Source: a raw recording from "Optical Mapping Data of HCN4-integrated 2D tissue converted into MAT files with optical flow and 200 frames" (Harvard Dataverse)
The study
A data deposit of 25 high-speed optical mapping recordings of cultured 2D cardiac tissue described as HCN4-integrated (HCN4 is a pacemaker channel). The README lists neonatal rat ventricular cardiomyocytes, calcium imaging and a 3 x 3 pixel spatial filter; these are inferred to apply here.

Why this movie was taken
It is recording 1219, one of the series, not chosen for its content. File-name code 0 is undocumented (inferred: dish or camera position), and it is unconfirmed that this position held living, labelled tissue; it may be empty. Grey level is the authors' normalised signal: brighter means higher calcium (inferred). It shows change over time, not anatomy or single cells. The baseline was removed, apparently by a temporal high-pass filter, so darkening after a bright phase can be a filter effect; dark grey can be resting tissue or no tissue. Fine grain and faint whole-field flicker may be instrument noise. One panel, 300 frames, each the mean of 2 stored frames (stored frames 201-800 of 4000); 164 x 164 px enlarged 2x; fixed contrast -0.4 to 1.0. Frame rate, pixel size, indicator, HCN4 cell location and any pacing or drug are unknown.

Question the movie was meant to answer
Does the normalised signal change over time in this field, and if so, where and in what pattern, or is there nothing distinguishable from noise?

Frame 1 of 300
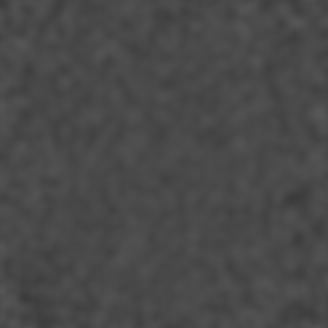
If this dish holds what the deposit describes, the system is a sheet of neonatal rat ventricular myocytes coupled by gap junctions, with the pacemaker channel HCN4 introduced into some or all of them. In such cells an action potential opens L-type calcium channels, and the entering calcium triggers further release from the sarcoplasmic reticulum through ryanodine receptors. SERCA and the sodium-calcium exchanger then clear it. Current passing through gap junctions brings neighbours to threshold, so calcium transients normally sweep across a monolayer as a wave. HCN4 opens on hyperpolarisation and carries an inward, depolarising current, which can push cells toward spontaneous firing. The recording can therefore test whether calcium rises at all here, and whether it starts at a focus, spreads, circles or stays local.

At this moment no group of cells shows a calcium transient. The signal sits close to the normalised zero across the whole field, with only weak, blotchy variation and no wavefront or active focus, and the close-up is equally flat. Myocytes in diastole between beats would look like this, but so would quiescent tissue or an empty dish, since baseline removal hides resting calcium and anatomy. Only a change over time can separate these.

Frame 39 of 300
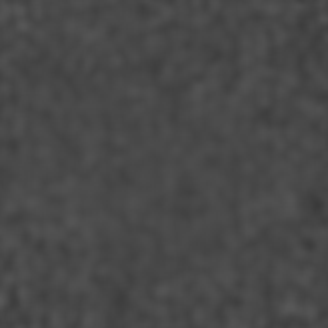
No cells produced a detectable calcium transient between frames 1 and 39. Two kinds of small fluctuation are present instead. The faint mottling rearranges without growing, persisting or moving in a consistent direction, and beneath it the whole field flickers up and down by no more than about 0.015 normalised units, highest at frame 22 and lowest at frame 30. A coupled myocyte sheet that fired would also give a rise shared by neighbouring cells, but one that starts somewhere, reaches other cells later and falls more slowly as SERCA and the sodium-calcium exchanger clear the calcium. Lamp or camera fluctuation is the likelier cause of a shared change this small and brief. The grain is about twice as strong in the corners as in the centre, which would fit weaker light there and therefore noisier normalised signal, not active cells at the margin.

The mottling at any one place tends to reverse within about two frames, so the temporal filter probably has a very short memory. It would keep the quick upstroke of a transient and erase most of a slow plateau. This stretch therefore does not separate a long diastole, or a rise too slow to pass the filter, from silent or absent tissue.

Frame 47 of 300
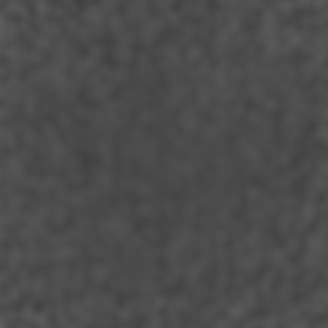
Still no cells show a calcium transient, although the whole field rises from frame 43 and by frames 46 and 47 stands about 0.02 normalised units above zero, the largest lift so far. Every part of the field reaches its height at frame 46 or 47 in no spatial order, so nothing behaves like a front or focus passing its rise to neighbours, and the mottling reshuffles as before. No frame in this stretch holds a larger event.

I would not call the lift activation. It is less than three times the usual frame-to-frame flicker, and lamp or camera fluctuation would lift everything together like this. The early foot of a calcium rise in a coupled sheet could also start faintly, but it should then climb steeply as the sarcoplasmic reticulum releases calcium, and reach some cells before others unless conduction is faster than the frame interval. Resting, silent and absent tissue all remain possible.

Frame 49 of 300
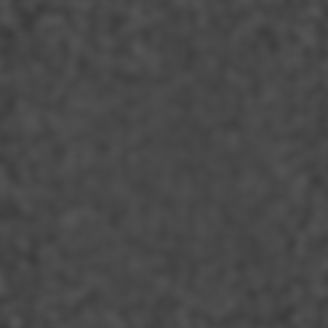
No cells produced a detectable calcium transient over these three consecutive frames, and the lift that peaked at frame 47 did not grow into one. The signal falls by more than half at frame 48 and sits just below zero at frame 49, across the whole field and without a front, a focus or a patch that outlasts its neighbours. This weakens the idea that the lift was the foot of a calcium rise, because sarcoplasmic reticulum release, once triggered in coupled myocytes, would be expected to carry the signal steeply upward before any decline.

A small rise and fall shared by the whole field is more likely lamp or camera flicker. I would not read the fall as calcium clearance by SERCA and the sodium-calcium exchanger, since no recognisable transient preceded it. The speed of the fall is little guide, as the filter itself would pull even a sustained rise back toward zero. The result still cannot tell myocytes resting between beats from silent tissue or an empty dish.

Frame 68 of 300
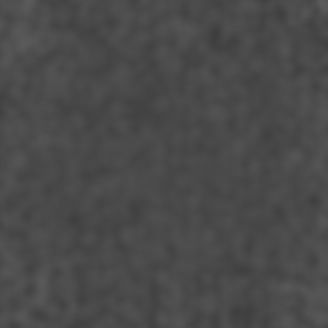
No cells produced a detectable calcium transient in any frame between 49 and 68. The signal stays within about 0.01 normalised units of zero, and the mottling reshuffles with no patch that persists, grows or hands its rise on to neighbours. The field sits slightly higher at frame 67 and still does at 68, somewhat more along one margin, but the lift has no front and is only about half the one at frames 46 and 47. Flicker or uneven light is the likelier cause, although the next frames must show whether it climbs.

If HCN4-expressing myocytes are present, they have not driven a visible beat here. HCN4 current alone would not show: it depolarises the membrane, and calcium rises substantially only once L-type channels open. A calcium rise much slower than the filter's short memory could also be flattened before it reached the display. Slow diastole, silent tissue and an empty dish all remain possible.

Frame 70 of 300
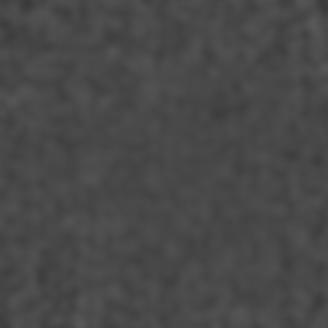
No cells produced a detectable calcium transient across these three consecutive frames, and the faint lift at frame 68 did not become one. It holds unchanged at frame 69, including the slight excess along one margin, and both are gone at frame 70; neither steepens or advances into the neighbouring field. The mottling is rearranged from each frame to the next, even in the area that changed most.

Shared lifts of this size are ordinary in this recording, and this one fades without a front as the larger one at frames 46 and 47 did, which strengthens the case for flicker or uneven light. Regenerative calcium release would be expected to recruit neighbouring myocytes through gap junctions once it began. A weak subthreshold rise in calcium cannot be excluded, but nothing here stands out from noise. Resting, silent and absent tissue remain indistinguishable.

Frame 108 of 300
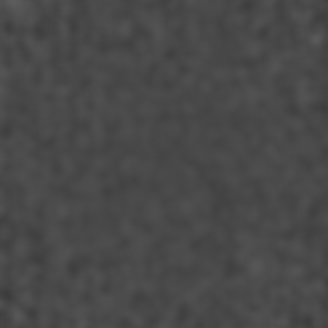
No cells produced a detectable calcium transient in any frame between 70 and 108. The liveliest moment is a shared swing: the field dips at frame 95, rises by frame 99 to about 0.017 normalised units and drops as far below zero by frame 101. The rise comes within one frame everywhere, with no front or focus, and it has already been reversed two frames later, so I read it as flicker and not as a wave recruiting myocytes through gap junctions. A small bright spot near one corner at frame 108 is no larger than the grain usual at the margins, so I would not call it a focus of firing.

More than a third of the movie has now passed without a visible beat. Rapid repetitive firing or a continuously circulating wave would have had to rise here repeatedly, so either is unlikely unless its signal is too weak or too slow to survive the filter. Slow pacemaking is less constrained, because the unknown frame rate leaves room for a long diastole. Quiescent myocytes, poorly labelled tissue and an empty dish would all still look like this.

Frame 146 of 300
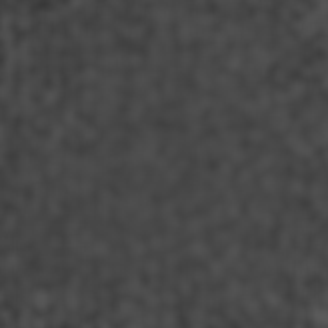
No cells produced a detectable calcium transient in any frame between 108 and 146. The whole field keeps flickering by up to about 0.015 normalised units, with brief lifts at frames 109 and 124 and dips at frames 132, 133 and 145, while the mottling is rearranged each time. The small bright spot near one corner at frame 108 is gone by frame 114, when a similar one sits near the opposite corner and then disappears in turn. Neither recruits its surroundings, so they look like the stronger marginal grain and not firing foci.

The dips are not convincing traces of a beat. A high-pass filter can leave a dip after a large transient, but the dips here are no larger than the lifts and none follows a rise that stands out from the flicker. Nearly half the movie now lacks visible activity, but slowly paced myocytes, quiescent or poorly labelled tissue and an empty dish still cannot be told apart.

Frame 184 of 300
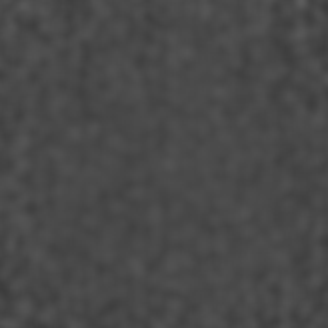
No cells produced a detectable calcium transient in any frame between 146 and 184. The whole field flickers within about 0.015 normalised units, with lifts at frame 153 and over frames 166 to 169, but the lifts have no front and no patch persists or recruits its neighbours. The slightly coarser grain near one upper corner at frame 184 matches the marginal noise seen before.

In paced neonatal rat monolayers at room temperature, calcium takes about 65 ms to climb and about 280 ms to recover by a third [PMC5943481]. At the high rates typical of optical mapping each beat should therefore span many frames. That does not make it easy to see here: the short-memory filter would keep mainly the upstroke, and would weaken even that if it took many frames. The same high rate would make the whole stretch short, leaving room for a long diastole in slowly paced cells. Calcium sparks or waves confined to single myocytes could also be lost in the spatial filtering, so this is an absence of visible tissue-level firing, not proof of silent cells or an empty dish.

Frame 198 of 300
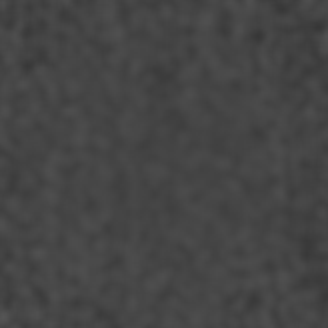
No cells produced a detectable calcium transient in any frame between 184 and 198. The mottling keeps changing, with no patch that lasts or recruits its neighbours. The whole field is about 0.02 normalised units low at frame 198, the deepest dip so far and about as large as the lift at frame 47. A shallower dip at frames 188 and 189 was reversed to a lift by frame 191. I would not read frame 198 as calcium clearance or as the filter's dip after a beat, because no rise standing out from the flicker came before it. Myocytes clearing calcium through SERCA and the sodium-calcium exchanger would follow a clear release, so an up-and-down alternation shared by the whole field fits lamp or camera flicker better.

Slow diastole, silent or unlabelled tissue and an empty dish remain possible.

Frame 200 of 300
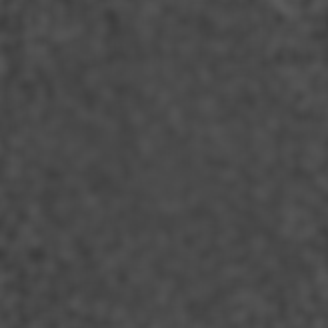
No cells produced a detectable calcium transient across these three consecutive frames. The dip at frame 198 had halved by frame 199 and was over by frame 200, when the whole field sat a little above zero, with no front or focus and with the mottling rearranged at each step. Fresh calcium clearance by SERCA and the sodium-calcium exchanger would not reverse so fast. The quick return alone cannot exclude a filter undershoot, since this filter appears to forget within a few frames, but an undershoot would need a clear rise just before it and there was none. Flicker remains the simpler reading.

The rise by frame 200 is itself small, well within the usual flicker, and it appears everywhere at once. A wave carried through gap junctions normally reaches some myocytes before others, although very fast conduction or a coarse frame interval could hide that delay. Only continued steep growth would make it a candidate calcium transient. Resting, silent, unlabelled and absent tissue remain indistinguishable.

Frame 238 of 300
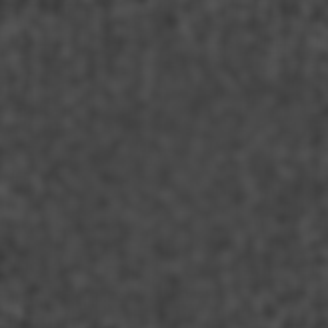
No cells produced a detectable calcium transient in any frame between 200 and 238. The small lift at frame 200 did not climb, and the field went on flickering within about 0.015 normalised units, with brief lifts at frames 204, 214 and 226 and a dip at 228. The mottling is rearranged every time, including in the area that changed most, and no patch recruits its neighbours. Faint streaks all aligned the same way, strongest at frame 227, probably reflect column noise in the camera; myocytes conducting along an aligned axis would be expected to show a front that advances.

Nearly four fifths of the movie now lacks visible tissue-level firing. If HCN4-expressing myocytes are present, either their pacemaker current has not brought the sheet to threshold in this window, or the calcium response is too weak or too slow to emerge from the filtered noise. Slow diastole, silent or unlabelled tissue and an empty dish remain possible.

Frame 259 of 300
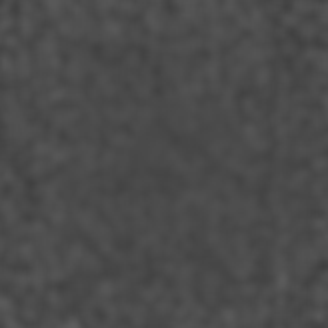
No cells produced a detectable calcium transient in any frame between 238 and 259. The field dips at frame 255, a little more toward one side, is back near zero by frame 257 and stands about 0.016 normalised units high at frame 259, one of the larger lifts so far. Every part of the field peaks in that same frame, with no front or focus, and the mottling is rearranged throughout.

I would not read this dip and lift as a beat: myocytes recruited through gap junctions would be expected to rise in sequence, and calcium release from the sarcoplasmic reticulum to climb well clear of the flicker. Whether the lift climbs further is for the next frames to show, although earlier lifts of this size faded. Slow diastole, silent or unlabelled tissue and an empty dish remain possible.

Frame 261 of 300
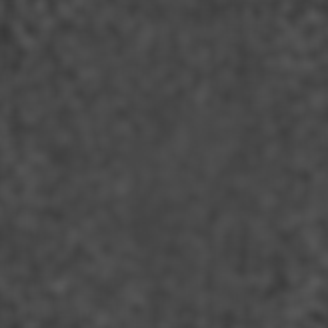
No cells produced a detectable calcium transient across these three consecutive frames, and the lift at frame 259 did not climb into one. By frames 260 and 261 the whole field has slipped back almost to zero, with no front or focus, and the mottling is rearranged at each step. A small bright spot at frame 260 is gone one frame later without its surroundings brightening, so it is probably grain; a local calcium release in a single myocyte would be hard to tell from this after spatial filtering.

The lift therefore joins the earlier ones that faded, and flicker remains the likelier cause. A transient too weak or too slow to emerge from the filtered noise cannot be excluded. That still leaves slow diastole, in which HCN4 current could be depolarising the membrane without raising calcium, as well as silent or unlabelled tissue and an empty dish.

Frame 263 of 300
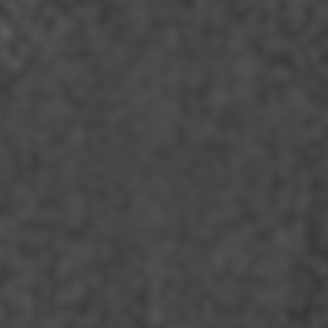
No cells produced a detectable calcium transient between frames 261 and 263, but the whole field goes on falling: it dips just below zero at frame 262 and reaches about 0.012 normalised units below it at frame 263. Together with the two frames before, this is a continuous decline from the lift at frame 259. In outline that resembles a small rise followed by clearance or by a filter undershoot. However, the lift was no larger than the usual flicker and came everywhere in one frame, so myocytes releasing calcium and clearing it through SERCA and the sodium-calcium exchanger are a poor explanation.

A few darker patches near one margin at frame 263 were not as dark one frame earlier. They look like the stronger marginal grain; any brightening at the same place just before was no larger than that grain. No frame so far holds a visible transient. This does not settle whether resting myocytes, silent or unlabelled tissue, or an empty dish lies underneath.

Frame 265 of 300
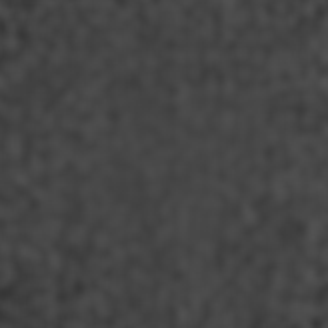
No cells produced a detectable calcium transient between frames 263 and 265. The whole field stays about 0.013 normalised units low in all three consecutive frames, so the decline from frame 259 has levelled off, with no front or focus. This is the longest unbroken fall so far, but its depth is within the flicker already seen in both directions, and no release large enough to need clearing preceded it.

The mottling is rearranged as before. The darker patches near one margin at frame 263 are not in the same places at frame 265, which supports reading them as marginal grain and not as myocytes clearing calcium. A small bright spot beside a darker one at frame 265 gives no sign of a focus recruiting its neighbours through gap junctions, because its surroundings have not brightened.

If HCN4-expressing myocytes are present, they have not brought the sheet to threshold in this short stretch, or their calcium response is too weak or slow to emerge from the noise. Slow diastole, silent or unlabelled tissue and an empty dish remain possible.

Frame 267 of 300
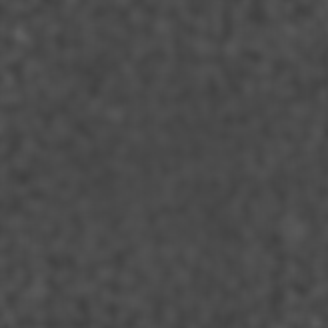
No cells produced a detectable calcium transient between frames 265 and 267. The whole field swings back from about 0.013 normalised units below zero to 0.011 above it by frame 267, without a front or a focus, and this lift is within the range of earlier ones that faded. The quick reversal fits the flicker reading of the preceding low better than calcium clearance. A release from the sarcoplasmic reticulum should carry the next frames steeply higher.

The small bright spot at frame 265 has not persisted, which supports reading it as grain. At frame 267 a faint bright patch lies about where a darker one sat two frames earlier, and another spot appears near the opposite corner. Such reversal within two frames is how the grain behaves under this filter, and neither spot has brightened its surroundings, so nothing shows one group of myocytes exciting the next.

The movie so far is still compatible with slow diastole in HCN4-expressing myocytes, silent or unlabelled tissue, or an empty dish.

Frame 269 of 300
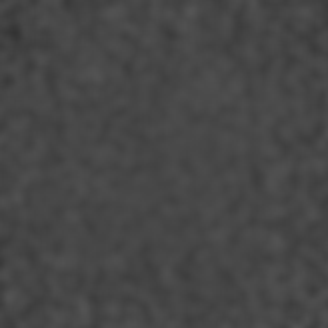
No cells produced a detectable calcium transient across these three consecutive frames, and the lift at frame 267 did not climb into one. The whole field slips below zero at frame 268 and to about 0.011 normalised units below it at frame 269, with no front or focus, so that lift joins the earlier ones that faded and flicker remains the likelier cause. Clearance by SERCA and the sodium-calcium exchanger is a poor explanation for the fall, because no recognisable calcium release preceded it.

The bright spot near one corner at frame 267 has nearly gone one frame later, and by frame 269 a dark patch lies about where it was. A bright spot turning dark within two frames is probably the temporal filter rebounding after a speck of noise. Its surroundings did not brighten with it as they would around a focus exciting neighbouring myocytes.

Slow diastole, silent or unlabelled tissue and an empty dish all remain possible.

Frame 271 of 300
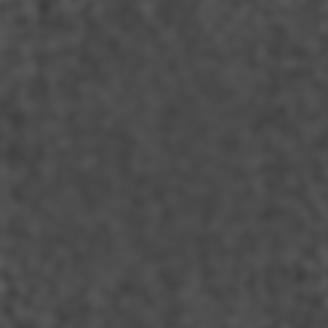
No cells produced a detectable calcium transient between frames 269 and 271. The whole field rises through zero to about 0.016 normalised units above it by frame 271, almost all of it in one frame, and nearly every part peaks together with no front or focus. The lift matches earlier ones that faded, so flicker remains the likelier cause. If this were the foot of sarcoplasmic reticulum release in coupled myocytes, the next frames should climb steeply.

Most of the mottling is rearranged at each step, but two dark patches along one margin each appear in about the same place in two consecutive frames: one at 269 and 270, the other at 270 and 271. Overlap between neighbouring frames is expected where a temporal filter smooths noise. The first patch lies where the bright spot of frame 267 was and turns bright again at frame 271, so it is better explained by filtered grain than by myocytes clearing calcium. Neither patch spreads.

The signal is still compatible with slow diastole, silent or unlabelled tissue, or an empty dish.

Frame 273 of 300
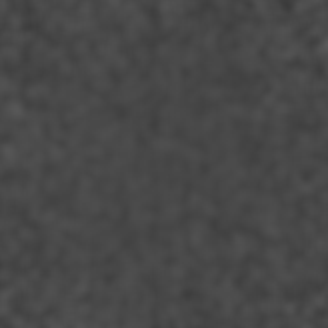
No cells produced a detectable calcium transient across these three consecutive frames, and the lift at frame 271 did not climb into one. More than half of it is gone at frame 272 and the whole field is just below zero at frame 273, without a front or focus, so flicker remains the likelier cause. Clearance by SERCA and the sodium-calcium exchanger would need a preceding release, and none was recognisable.

One dark patch near the margin lies in about the same place at frames 271 and 272, but by frame 273 a faint bright spot sits close to that position. Overlap for one frame followed by reversal is what filtered grain does throughout this recording. The bright spot has not raised its surroundings, so nothing suggests myocytes recruiting neighbours through gap junctions.

Slow diastole, silent or unlabelled tissue and an empty dish remain possible.

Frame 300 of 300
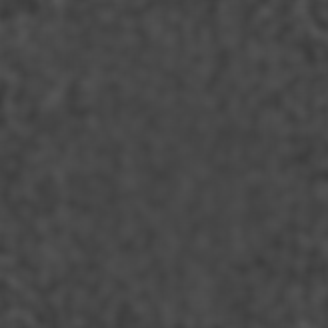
No cells produced a detectable calcium transient in any frame between 273 and 300, so the movie ends without visible tissue-level firing. The field dips at frame 278, sits a little high at frame 287, climbs to about 0.019 normalised units at frame 296, nearly the height reached at frame 47, and is below zero again by frame 300. The whole field peaks at frame 295 or 296 without a front or focus, which fits flicker better than release and clearance of calcium. A faint bright streak in the most changed area at frames 299 and 300 is absent at frame 298 and no stronger than the grain.

On the movie's question, the signal changes only by grain and by flicker shared across the field: no wave, circling activity or local focus. Other cultures of spontaneously beating neonatal rat cardiomyocytes averaged about 80 beats a minute [PMC2204056]. Such a rhythm would be absent here only if the clip is shorter than about one cycle, if its calcium signal did not survive the filter, or if the tissue was silent, unlabelled or missing. HCN4 function remains untested, because its current could depolarise myocytes below threshold without a calcium signal. The other stored frames, covering most of the recording, might separate these.

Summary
If the dish holds what the deposit describes, it is a sheet of neonatal rat ventricular myocytes coupled by gap junctions. When such cells fire, L-type channels admit calcium, ryanodine receptors release more from the sarcoplasmic reticulum, and SERCA and the sodium-calcium exchanger clear it. Gap-junction current recruits neighbours, so calcium normally rises as a travelling wave. HCN4 adds inward current during diastole and can push cells toward spontaneous firing.

No cells showed that sequence in any of the 300 frames. The whole field flickered within about 0.02 normalised units of zero, highest at frames 47, 99 and 296 and lowest at frame 198. The main lifts rose everywhere within about a frame and faded without a front. The longest unbroken fall, from frame 259 to 265, stayed within the same range. Local mottling reshuffled and no patch persisted or recruited neighbours. The sheet, if present, was resting, silent or responding too weakly or slowly to detect.

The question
The signal does change over time, but only as grain and as flicker shared across the field: no wave, focus, circling activity or lasting local patch. The peaks at frames 47, 99, 259, 271 and 296 come almost together everywhere, and the whole clip was followed frame by frame. A travelling rise of about 0.05 units would have stood out as an ordered front; one of about 0.01 would have been lost. The movie answers its question for visible events. Whether living, labelled tissue was present is not answered: baseline removal hides resting calcium and anatomy, and the filter may have flattened slow rises. Three sister recordings (1215, 1227 and 1231) show the same grain and flicker and no wave, so none serves as a positive control.

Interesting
First, no beating was seen. Spontaneously beating neonatal rat cultures averaged about 80 beats a minute, and reducing their native pacemaker current stopped them [PMC2204056], so added HCN4 should favour firing. Silence could mean slow pacing, HCN4 current too weak to bring the sheet to threshold, no tissue, or too short a clip: 600 stored frames last about 4.6 s at the 130 frames per second used in one similar study [PMC11351629], but only 0.6 s at 1000. I am confident of the missing visible activity, not its cause. The frame rate, pacing the dish, blocking HCN with ivabradine, and imaging cells and indicator directly would help.

Second, the noise shows what the processing can hide. At each place the grain reverses within about two frames and its slow components are strongly reduced, as a short-memory band-pass filter would do. A calcium upstroke in such monolayers takes about 65 ms [PMC5943481], so at a high frame rate the filter could weaken a real beat greatly. My confidence in the filtering is fairly high, in its effect on a beat moderate. Unfiltered traces and the processing code would test it.

Third, the flicker and the margins look instrumental. All four recordings share a sharp rhythm of one cycle per 2.5 displayed frames and grain about twice as strong in the corners as in the centre. A fixed rhythm and a fixed pattern fit lamp or camera and uneven light much better than cells. The uneven grain also argues that pixels were not each scaled to their own noise peak; scaling to a larger event outside this clip, or to baseline fluorescence, stays possible. Raw fluorescence, a brightfield image and a cell-free dish would settle these points.

